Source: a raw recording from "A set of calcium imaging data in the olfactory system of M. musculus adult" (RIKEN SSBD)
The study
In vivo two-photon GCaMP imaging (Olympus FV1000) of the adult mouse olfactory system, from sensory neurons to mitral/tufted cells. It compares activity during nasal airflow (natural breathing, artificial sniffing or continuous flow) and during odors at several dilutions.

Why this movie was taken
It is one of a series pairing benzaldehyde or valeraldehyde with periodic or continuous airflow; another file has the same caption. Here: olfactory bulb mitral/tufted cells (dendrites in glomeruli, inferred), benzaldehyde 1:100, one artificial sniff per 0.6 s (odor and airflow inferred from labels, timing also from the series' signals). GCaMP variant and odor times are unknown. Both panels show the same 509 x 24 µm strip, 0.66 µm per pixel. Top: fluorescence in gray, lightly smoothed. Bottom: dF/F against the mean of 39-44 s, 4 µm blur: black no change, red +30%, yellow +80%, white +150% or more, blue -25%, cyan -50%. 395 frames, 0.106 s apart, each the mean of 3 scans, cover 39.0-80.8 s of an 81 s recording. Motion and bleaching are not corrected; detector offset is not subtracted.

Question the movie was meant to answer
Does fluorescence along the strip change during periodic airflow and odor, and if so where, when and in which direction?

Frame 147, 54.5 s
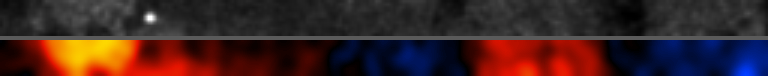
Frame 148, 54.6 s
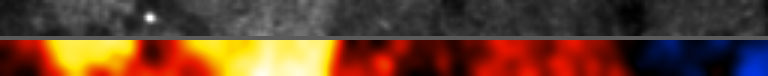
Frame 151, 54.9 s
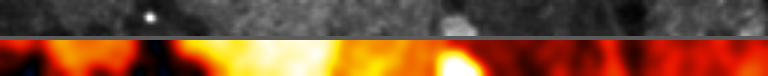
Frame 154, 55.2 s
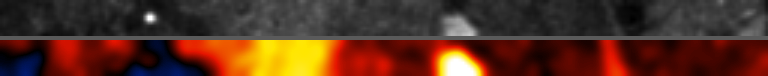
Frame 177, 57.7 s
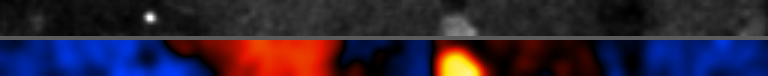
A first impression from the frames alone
The suppressed first patch sits near the level the far end reaches when the sniff rhythm stops, and does not fall further at that stop. Seen: the patch responds first (+60-85%), crosses its mean by about 55.6 s, then stays near -18 to -20% with almost no rhythm. When the sniff rhythm vanishes near 72.6 s, the far end falls to about -20% but this patch does not move. Because the baseline was taken during airflow, both levels may mean complete loss of airflow drive. This occlusion favours silenced sensory input over added inhibition, for example receptor adaptation or antagonism, or presynaptic inhibition. Undetermined detector offset means the matching percentages are only suggestive.

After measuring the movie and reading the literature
Odor-silenced glomerulus ignores airflow stop, sits unusually low
After a brief burst to benzaldehyde, one patch of the mouse smell centre (probably one glomerulus) goes dark and does not react when the air puffs stop, but after another odor the same patch gets brighter without airflow, so losing its air-driven input probably cannot by itself explain the darkness.

The needed test, fluorescence with airflow off before any odor, exists in none of the six movies, so what follows rests on a substitute.

The observation holds. A patch of mitral/tufted dendrites, probably one glomerulus, rises 80% to benzaldehyde, crosses baseline a second later and stays about 19% below. Sniff modulation drops from 1.18 units to 0.03-0.06. At about 72.6 s the far end loses 6.0 units; the patch changes by -0.02, within 1-2% of its baseline even against trend. Suppression without a lasting fall at the stop occurs in 3 of 3 benzaldehyde movies.

The quantitative match is weaker. About 12 display units of pedestal lie beneath the image; above it the losses are 60% and 40%. Scaled by sniff amplitude they are alike, 2.8-3.0 and 2.7, which favors the first reader. But the patch is nearly as dark as the darkest tissue, so there may be little left to lose.

The first reader said an airflow-off level well above the suppressed level would refute occlusion. After valeraldehyde, when airflow stops, the same patch climbs to 1.26, 1.26 and 1.39 of its airflow baseline in 3 of 3 movies, while the far end falls to 0.39-0.45. In each, 5 of 5 cycle means exceed all 25 baseline cycles. After benzaldehyde the patch sits at 0.40-0.46 (3 of 3); in 1 of 3 it recovers to 0.84 without airflow. Loss of airflow drive alone is therefore probably insufficient (about 0.7).

Against this: every airflow-off period follows odor, so the rise may be an after-effect. The patch first dips to 0.78-0.88, showing that it does receive airflow drive; part of the patch rises only 9-11% in two movies; and two of three benzaldehyde movies barely recover. Odor footprints (r 0.88-0.97) support the same patch across odors, but the focal plane differs somewhat. Averaging and blur could not create the suppression; including the detector offset did create the apparent percentage match.

Mechanism is untested. Receptor neurons may adapt, block or be antagonised, or dendrites may be inhibited. The nearest paper opened, PMC8059884, finds suppressed mitral/tufted calcium nearly always paired with suppressed glutamate, favoring lost drive; suppression survives GABA-B block in PMC8578712. Basal activity has endogenous and airflow-driven parts (PMC13116878).

Suppression of this kind is known. What is left as new is one comparison, at one site, with airflow-off levels after two odors, in six movies apparently from one animal. The source paper could not be read.

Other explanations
1. Pure occlusion (suppressed level = airflow-off level). For: no step beyond 1-2% of baseline at the stop in 74; drop per sniff amplitude 2.8-3.0 vs 2.7; brief dip at airflow stop in 3 of 3 valeraldehyde movies. Against: P1 then exceeds baseline without airflow in 3 of 3 valeraldehyde movies and recovers in 1 of 3 benzaldehyde movies. About 0.25-0.3 as the full explanation.
2. Floor effect: P1 too dim to show either loss of drive or added inhibition. For: level near the dark gap. Against: not testable without true offset. It can coexist with any mechanism and weakens 'no further fall' as evidence; contributes with probability 0.5.
3. Active inhibition, or M/T after-hyperpolarization. For: level below the airflow-off level of the valeraldehyde movies; the rise there follows the stop of airflow and far-end activity, as disinhibition would. Against: PMC8059884 finds M/T suppression nearly always accompanied by glutamate suppression; nothing inhibitory was measured. About 0.3.
4. Presynaptic GABA-B. Against, from print: M/T suppression persisted under CGP35348 (PMC8578712). About 0.05.
5. Valeraldehyde after-effect: the rise is a rebound or lingering odor response, not the resting airflow-off level. For: only post-odor periods exist. Against: P1 was below or near baseline (0.83, 0.92, 1.03) for seconds before the stop, and the rise starts at the stop. About 0.3; it would restore rival 1.
6. Averaging, excerpting, drift, bleaching or a different focal plane. 3-scan averaging (0.106 s) and 4 um blur cannot create a 25 s patch-limited change. The excerpt (39-81 s) does hide any earlier airflow-off period. dF/F with offset included did create the apparent percentage match. Different focus across movies (baseline profile r 0.82-0.98) limits cross-movie comparison, but each ratio uses its own movie's baseline. Under 0.05 for the suppression itself.

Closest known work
Nearest: PMC8059884 (opened by passages): suppressive M/T calcium responses nearly always came with glutamate suppression, attributed to receptor-neuron adaptation, receptor-level inhibition or less external-tufted drive. Same: M/T suppression below baseline. Differs: glutamate measured; no airflow-stop test in the passages read. Left as new: only the comparison, in one patch, of the suppressed level with post-odor airflow-off levels.
PMC8578712 (opened by passages): M/T suppression persists under GABA-B block. Differs: pharmacology, no airflow-off reference.
PMC8474650 (opened by passages): complex and polarity-changing M/T glomerular responses, suppression in a minority (9/500 purely suppressed). No airflow switch in the passages read.
PMC13116878 (opened by passages): basal glomerular activity partly airflow-driven, partly endogenous, falling with nostril plugging. Supports an airflow-independent component but also, against the rise seen here, reports a net fall without airflow; awake.
PMC7335155 (opened by passages): antagonism in receptor neurons with mixtures; not M/T.
PMC4585128 (abstract only): habituation reflects reduced peripheral input; wide-field, repeated odor.

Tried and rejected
- Matching raw percentages as evidence: separate to about -60% and -40% once the display pedestal is removed.
- Drop/sniff amplitude as proof of occlusion: similar (2.8-3.0 vs 2.7) but assumes equal tonic/phasic ratios; undefined in the continuous-flow movies 73 and 77.
- Decay kinetics: P1 tau 0.50-0.69 s, far end 0.27-0.64 s in benzaldehyde movies; too variable and indicator-limited.
- P3 (x 350-425) also loses its rhythm and has only a slight step at the stop (-0.22; null mean 0.32, SD 0.11), so non-response is not unique to P1.
- Benzaldehyde P1 recovery without airflow as a general result: only 1 of 3.
- Step test against post-odor windows in valeraldehyde: inflated by recovery trend (78: 3.28, SD 1.42; 79: 2.23, SD 0.78); replaced by baseline cycle means.
- Drift, saturation, repeated frames: excluded.

